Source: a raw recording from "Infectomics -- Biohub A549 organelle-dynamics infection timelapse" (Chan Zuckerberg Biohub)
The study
Live A549 human lung adenocarcinoma cells carrying fluorescent reporters are imaged over time on Mantis, a combined label-free and light-sheet microscope, under three conditions: uninfected, dengue virus (MOI 5) and Zika virus (MOI 5), with 81 fields each. The collection pairs fluorescence with label-free imaging to follow cell organisation during infection.

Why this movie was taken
It is one field of the dengue well, not chosen for what it shows, so it may be uneventful. Left: fluorescence, green = CAAX-mScarlet (plasma membrane), magenta = H2B-IFP (nucleus). Right: label-free phase of the same field, one plane. There are 11 frames, 120 min apart, from 5 h to 25 h after infection (taking the archive's 'hours post perturbation' as the first frame); 0.260 µm per pixel. No channel reports which cells are infected. Fluorescence is a projection that may not span the cells' whole depth, shown with gamma 0.7 and fixed contrast; the brightest parts can saturate. Bleaching, drift and focus are uncorrected. Fields of one well can overlap, so they are not independent replicates.

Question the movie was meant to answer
What, if anything, changes in the shape, membrane, nuclei, number and arrangement of the cells between 5 h and 25 h after dengue virus was added?

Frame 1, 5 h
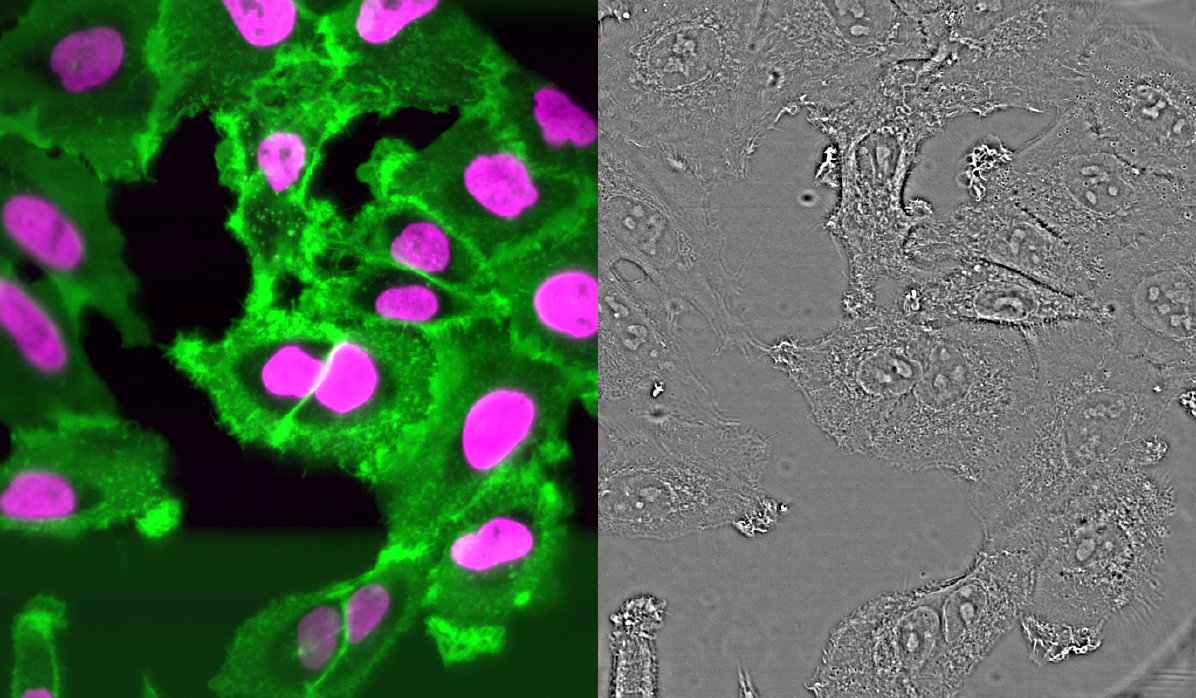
These A549 cells are lung-derived epithelial cells that spread on the substrate, crawl with actin-driven edges, form loose contacts and divide roughly daily. The prenylated CAAX reporter outlines the plasma membrane and some internal vesicles, while H2B marks chromatin. In other work, dengue enters by endocytosis, fuses from acidified endosomes and copies its RNA on remodelled ER near the nucleus, with new virions typically released from about half a day onward. The experiment asks whether that burden alters cell shape, adhesion, division or survival; since nothing here reports infection, any change can only be tentatively tied to virus.

At 5 h the cells look healthy and subconfluent. They are flat and well spread around open, cell-free substrate, with CAAX-rich ruffles and fine protrusions at free edges; phase shows the ruffles as dense, folded clumps. Nuclei are smooth and mostly oval with clear nucleoli, and none is condensed or fragmented, so I see no mitosis or apoptosis. Two closely paired nuclei in the centre are separated by a bright CAAX sheet, as is a pair near the bottom; these are two abutting cells each, probably recent sisters. H2B level varies between cells, probably from uneven reporter expression. Viral entry and early translation may be under way, but no cytopathic effect is visible.

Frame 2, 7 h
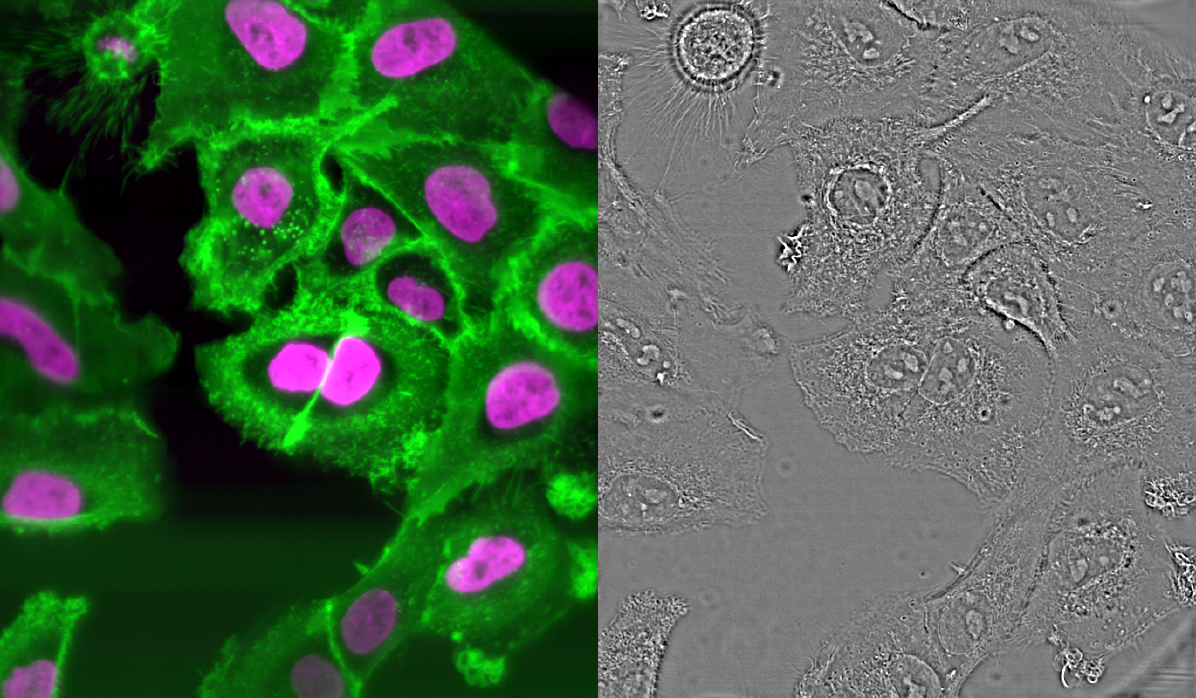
One cell next to the upper free space has entered mitosis, and its neighbours have crawled together. The flat cell seen there at 5 h has probably become this sphere: adhesions disassemble and cortical tension rises, leaving CAAX-lined retraction fibres radiating over its former footprint. Its H2B is compacted into a short, irregular bar, which fits prometaphase or metaphase better than the fragments of apoptosis. The fluorescence projection may miss part of so tall a cell. At least this cell, infected or not, is still cycling.

Below it, the narrow cell with the tapered nucleus has spread and its nucleus has rounded. The gap between it and the cells above the central pair has closed as those cells advanced, one nucleus moving about 14 µm, and ruffled free edges have become continuous contacts with only small holes. The larger open space on its other side remains. CAAX-positive vesicles cluster near its nucleus, probably endosomes, but they were present at 5 h and do not indicate infection. The central pair keeps its dividing membrane. Interphase nuclei remain smooth and intact, with no clear cytopathic effect.

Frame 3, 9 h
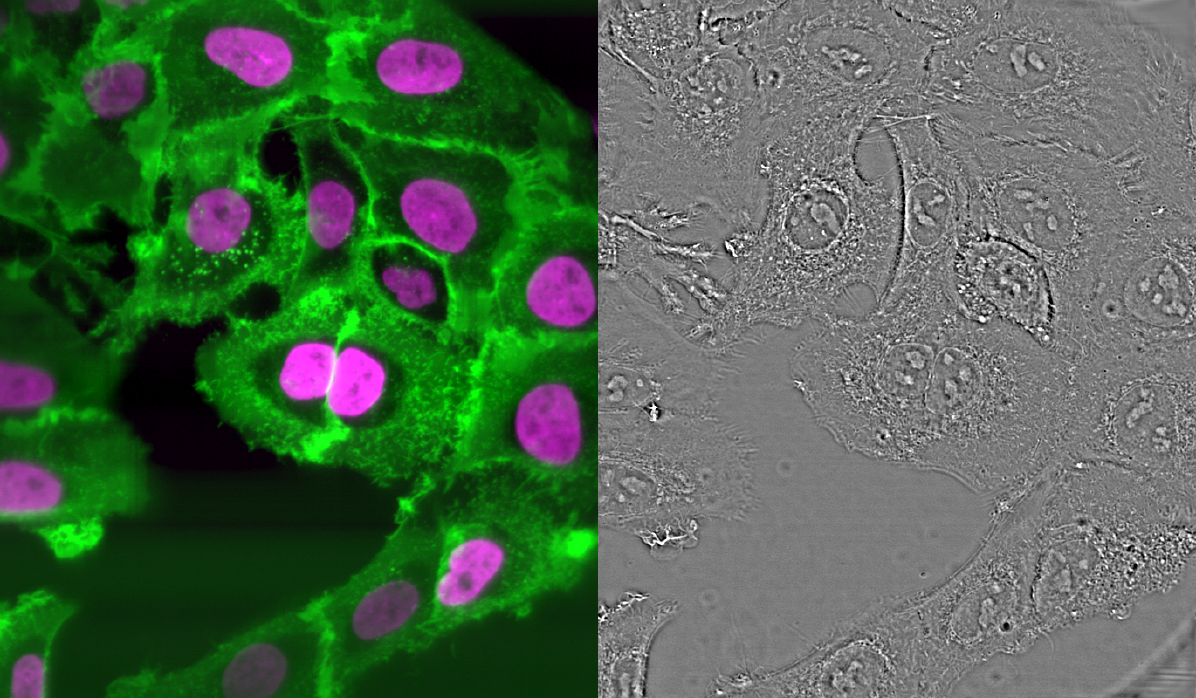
The mitotic cell has left division and flattened. Where the sphere stood at 7 h, a broad CAAX-lined sheet now surrounds a smooth, rather dim H2B nucleus, probably one daughter that has decondensed its chromatin and rebuilt its adhesions. A second nucleus at the field edge may be its sister, but anaphase and cytokinesis fell between frames. This supports mitosis over apoptosis and shows that this cell, infected or not, could complete division.

Spreading of this sheet, with the vesicle-rich cell moving toward it, has bridged much of the upper gap, leaving thin strands and small holes. On the vesicle-rich cell's other side, the neighbour that crawled up by 7 h has been drawn out into a narrow strip, and a hole between the two has widened, so these contacts remain labile.

The small cell above the central pair is compact, with strong phase contrast and a more irregular nucleus. That could be crowding, retraction or early stress; its H2B shows no fragmentation. Elsewhere nuclei remain intact, with no clear cytopathic effect.

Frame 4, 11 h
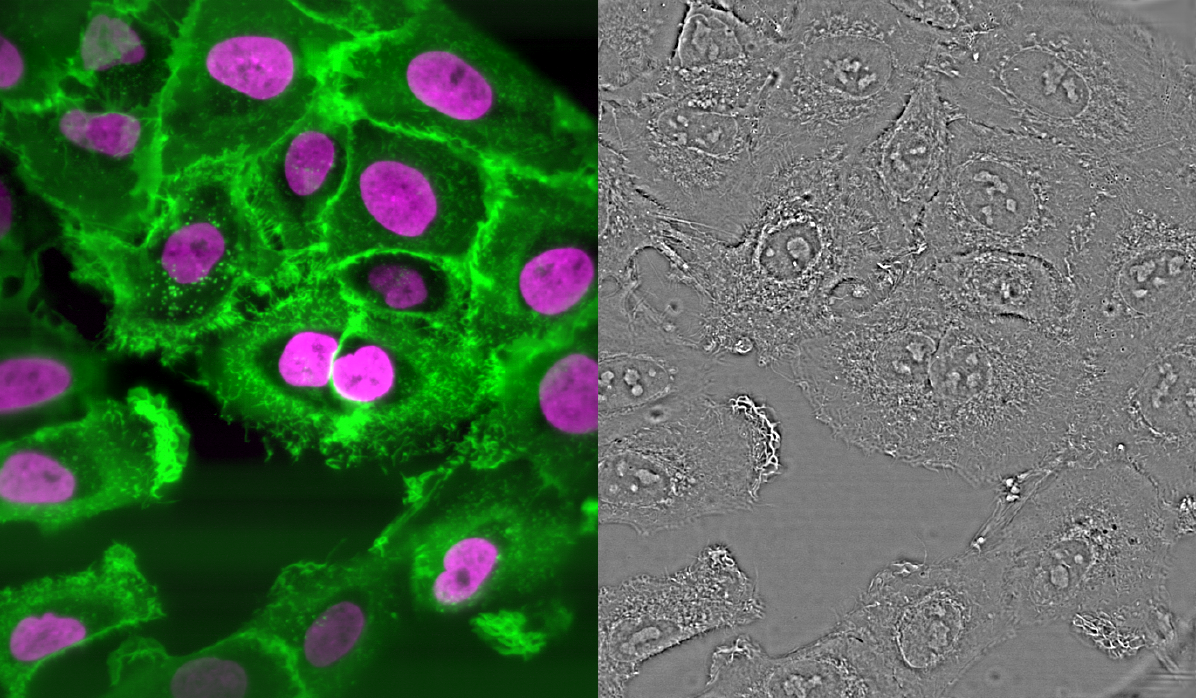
The cells are closing gaps within the sheet while cells at its margins push into free substrate, so migration and contact formation continue. The narrow cell has shortened and broadened, and the hole between it and the vesicle-rich cell has almost closed. Interdigitating CAAX-rich protrusions now bridge this contact, leaving only small pores. Across the open space, a cell facing the central pair has advanced behind a thick, folded ruffle, dense in both CAAX and phase, probably driven by branched-actin assembly. Other free-edge cells ruffle too.

The small cell above the central pair has elongated and lost some of its strong phase contrast. Its nucleus remains dim and indented but unfragmented, which favours crowding or temporary retraction over progressive death, though stress remains possible. The central sisters stay separated by membrane; the notch in one nucleus is probably mechanical.

Two patchy nuclei now lie near the earlier division site; they may be its daughters, but the two-hour gap prevents certain tracking. I see no new mitosis, apoptosis or clear cytopathic effect.

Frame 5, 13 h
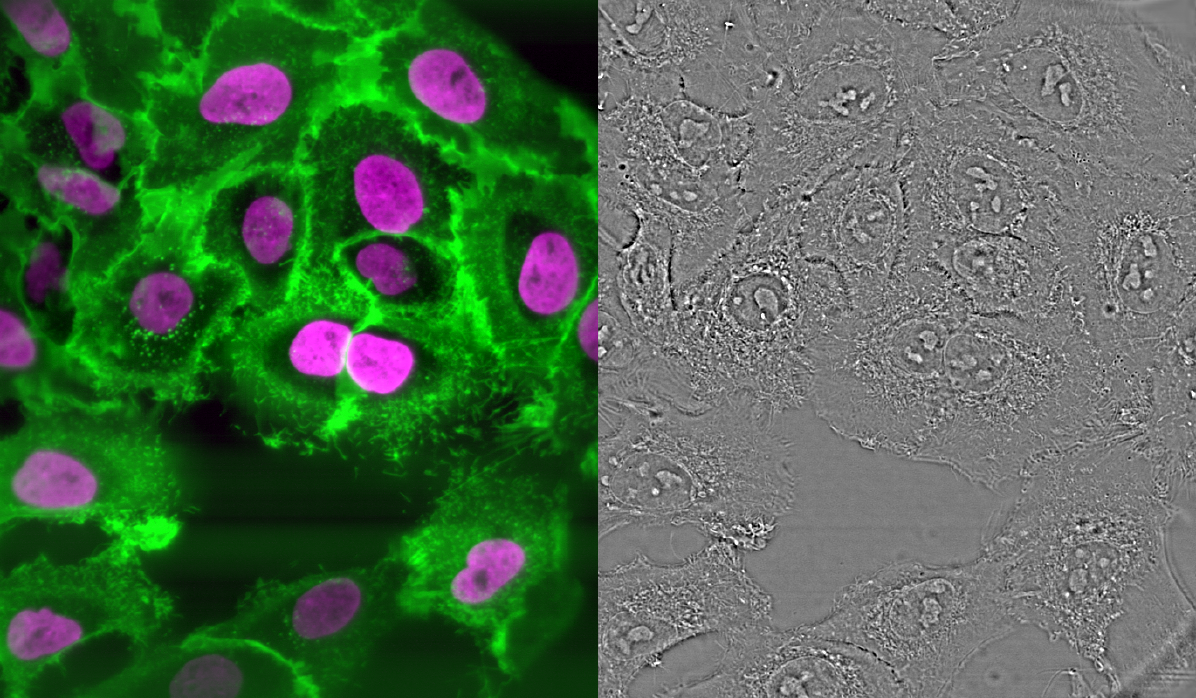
Ruffling edges are giving way to flat lamellae and contacts as the sheet keeps closing. The cell facing the central pair has lost its thick, CAAX-rich ruffle and now extends a thin sheet that meets the upper group; dense folds remain mainly where it touches the cell below. The lower-right cell has likewise lost its ruffle and broadened its connection to the sheet. Probably lifted membrane has resettled while adhesions anchored the new lamella, with contact damping protrusion.

Above, the vesicle-rich cell and its formerly narrow neighbour have shifted together and broadened, filling much of the remaining gap beside them. The small cell above the central pair has lost its dark retracted margin, and its nucleus is fuller with clear nucleoli, further favouring reversible crowding over death.

The central sisters' nuclei remain pressed against their dividing membrane, and the notch has smoothed, consistent with mechanical deformation. No new mitosis, apoptosis or clear cytopathic effect is visible; any dengue replication remains undetected here.

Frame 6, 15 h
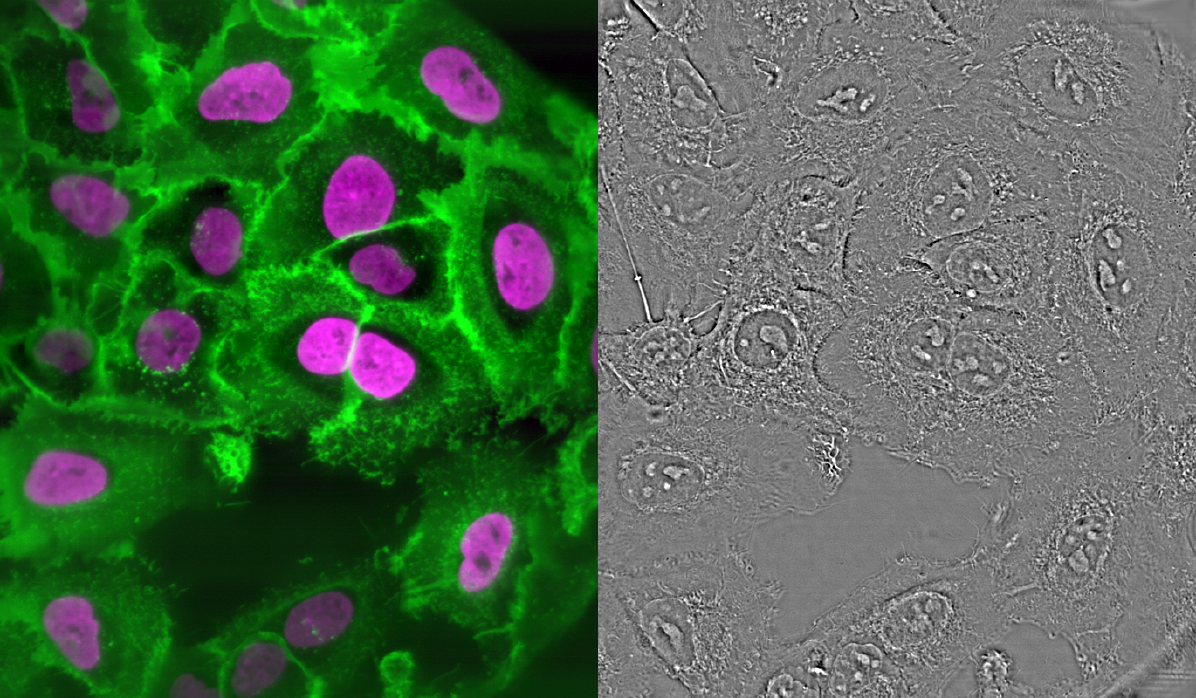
The upper-left cells are rearranging while still in contact, so the sheet remains fluid. The vesicle-rich cell and its once-narrow neighbour have each shifted roughly 10 µm, and two formerly close patchy nuclei have separated as their cells spread apart. A compact cell with a dim nucleus now abuts the vesicle-rich cell. It was probably the elongated one at the field edge, contracted or crowded rather than dying, since its H2B is unfragmented.

The cell facing the central pair has extended its lamella and closed the hole beneath it. CAAX-rich folds around small pits now cap its tip, so ruffling has resumed rather than been permanently damped; the pits could be macropinocytic cups.

At the bottom, two small, dim nuclei occupy the place of one larger nucleus, suggesting a division between frames, though a cell entering from below is possible. The small cell's nucleus is notched again, beside a neighbour's encroaching nucleus, which fits fluctuating compression. No clear cytopathic effect is visible.

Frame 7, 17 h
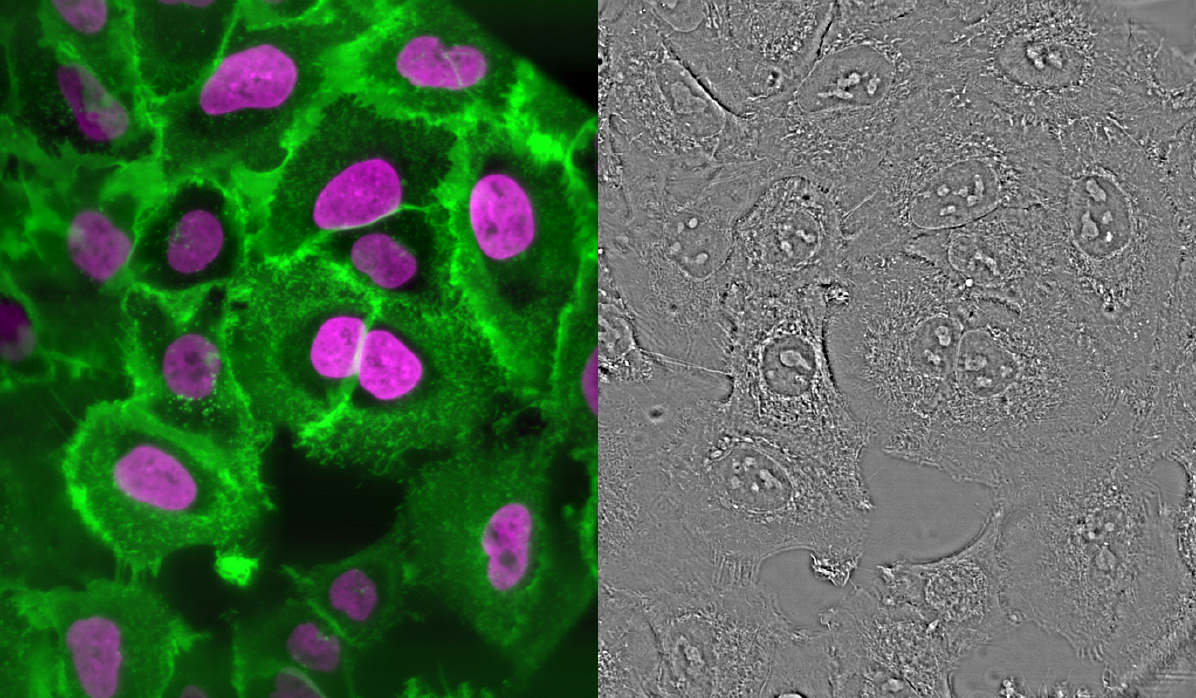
A division has probably finished at the bottom of the main gap, while one cell moves its whole body into the sheet. The larger dim nucleus there at 15 h is replaced by two equal, smaller ones (about 130 µm² each, from about 195), with clumped H2B, no clear nucleoli and a CAAX membrane between them. Its perinuclear CAAX spots also appear in both, and the cell below keeps its own nucleus, so these are probably daughters re-entering interphase rather than cells that crawled in. The upper one borders the gap with a broad concave edge.

The cell facing the central pair carried its nucleus about 20 µm into the sheet and now presses against the vesicle-rich cell. Its margin is compact and CAAX-rich, and comb-like fibres along its lower edge, clear in phase, look like retraction fibres. Actomyosin contraction has probably pulled it off part of its old footprint, opening a hole beside the cell below.

The compact cell beside the vesicle-rich cell has left that contact; the nucleus at the field edge may be its own. The small cell's notch has softened, while the nucleus above it is flattened along their shared membrane, supporting mechanical deformation. At the upper right, a CAAX line crosses a cleft nucleus, probably an overlying fold or neighbour's edge; phase favours one nucleus. No death or clear cytopathic effect is visible.

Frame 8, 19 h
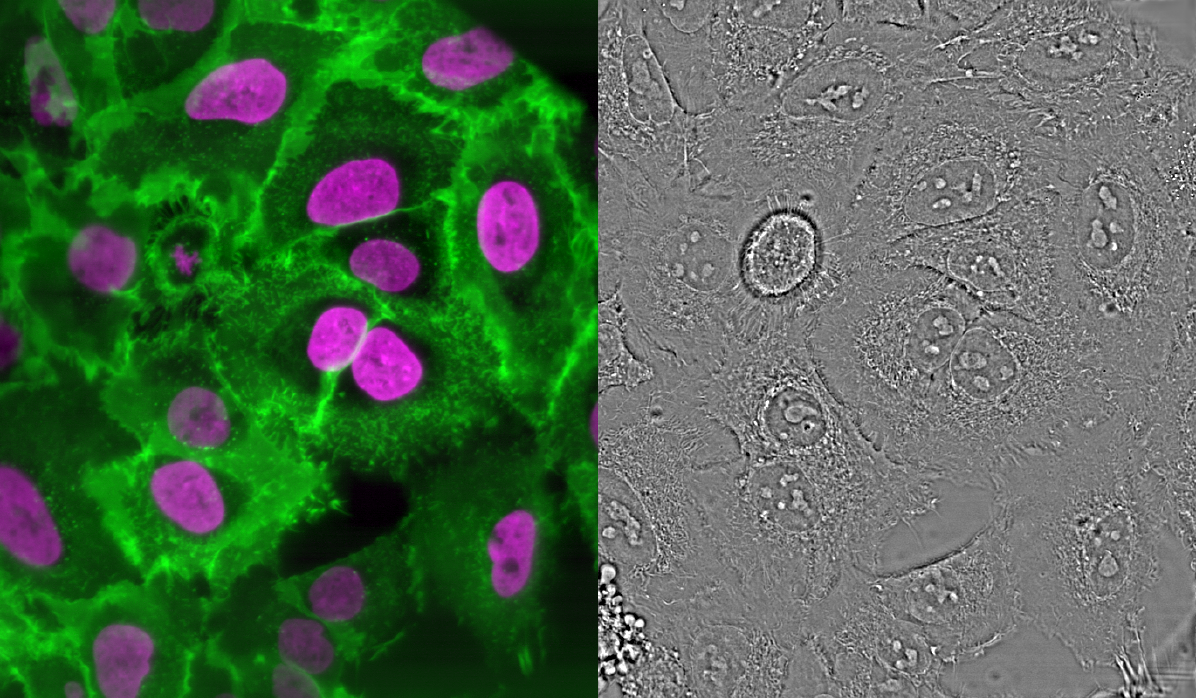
A second cell is caught in mitosis, showing that at least some cells in this dengue well are still cycling at 19 h. The flat cell directly above the vesicle-rich one, probably its once-narrow neighbour, has rounded into a phase-dense sphere anchored by radiating retraction fibres. Its nucleoli are gone and its H2B forms a small, irregular cluster, which fits prometaphase better than apoptotic fragmentation. The two probable daughters below the main gap have meanwhile enlarged their nuclei in step, to about 170 µm², with nucleoli re-formed, as expected in early interphase.

The contracted cell has respread. Its nucleus now sits against the vesicle-rich cell's, the dense CAAX tuft at its tip has gone, and its new lamella has closed the hole behind the comb-like fibres, so that retraction was temporary. The main gap has shrunk to a small opening. A large elongated nucleus has entered from the field edge. The upper-right nucleus is smooth without its crossing line, supporting an overlying fold.

Clustered round bodies at the lower-left edge could be blebs of a dying cell, but with no matching H2B signal they may be debris. Clear cytopathic effect remains absent.

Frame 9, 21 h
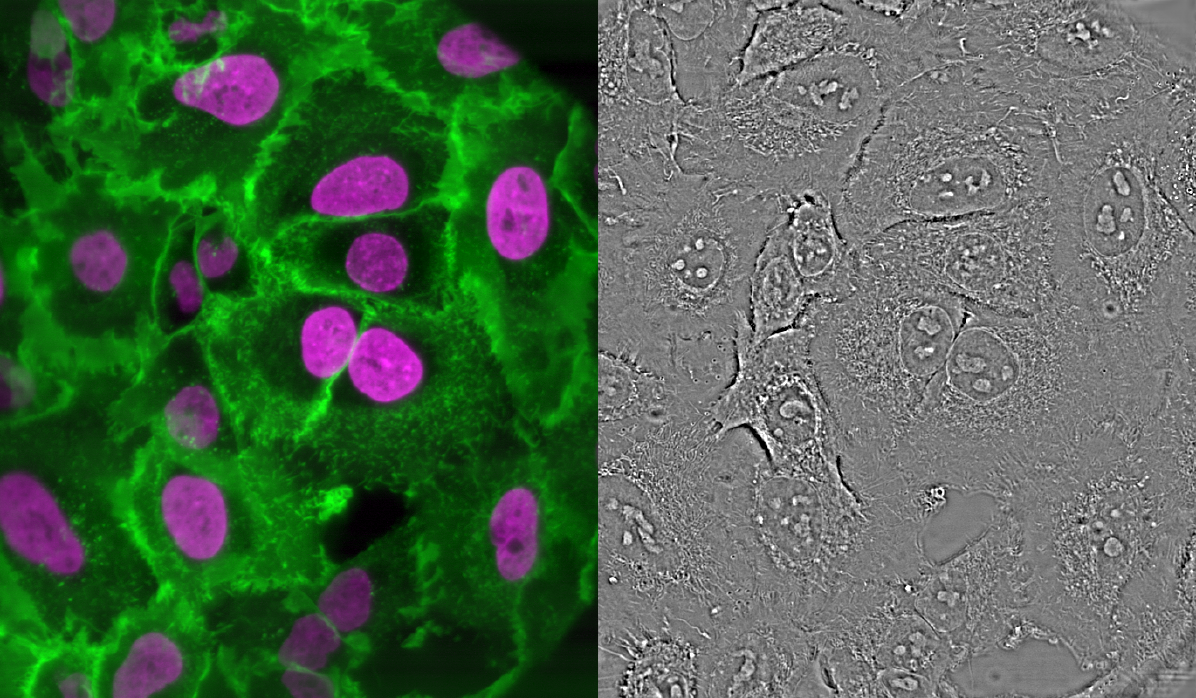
The second mitotic cell has completed division. Two small daughters now occupy the sphere's place, each with an intact, rather dim H2B nucleus and re-formed nucleoli, and CAAX membrane outlines and separates them. Anaphase and cytokinesis fell between frames, but this outcome confirms mitosis over apoptosis. The daughters are still narrow, with strong phase margins, so they probably have not fully respread in the crowded space between neighbours.

The vesicle-rich cell below them has drawn in its sides, leaving pointed corners and steep phase edges. Its nucleus and nucleoli remain intact, so actomyosin contraction or crowding is likelier than death, though early stress is possible. A cell at the upper edge has a similarly compact outline.

The small cell above the central pair now has an almost circular nucleus, its largest so far at about 210 µm², with more speckled H2B. That could be eased compression, or a nucleus enlarged for division whose chromatin is starting to condense. A dense CAAX ruffle has formed beside the main gap, which has narrowed further. The round bodies at the lower-left edge have largely gone, so they give no evidence of spreading death. No clear cytopathic effect is visible.

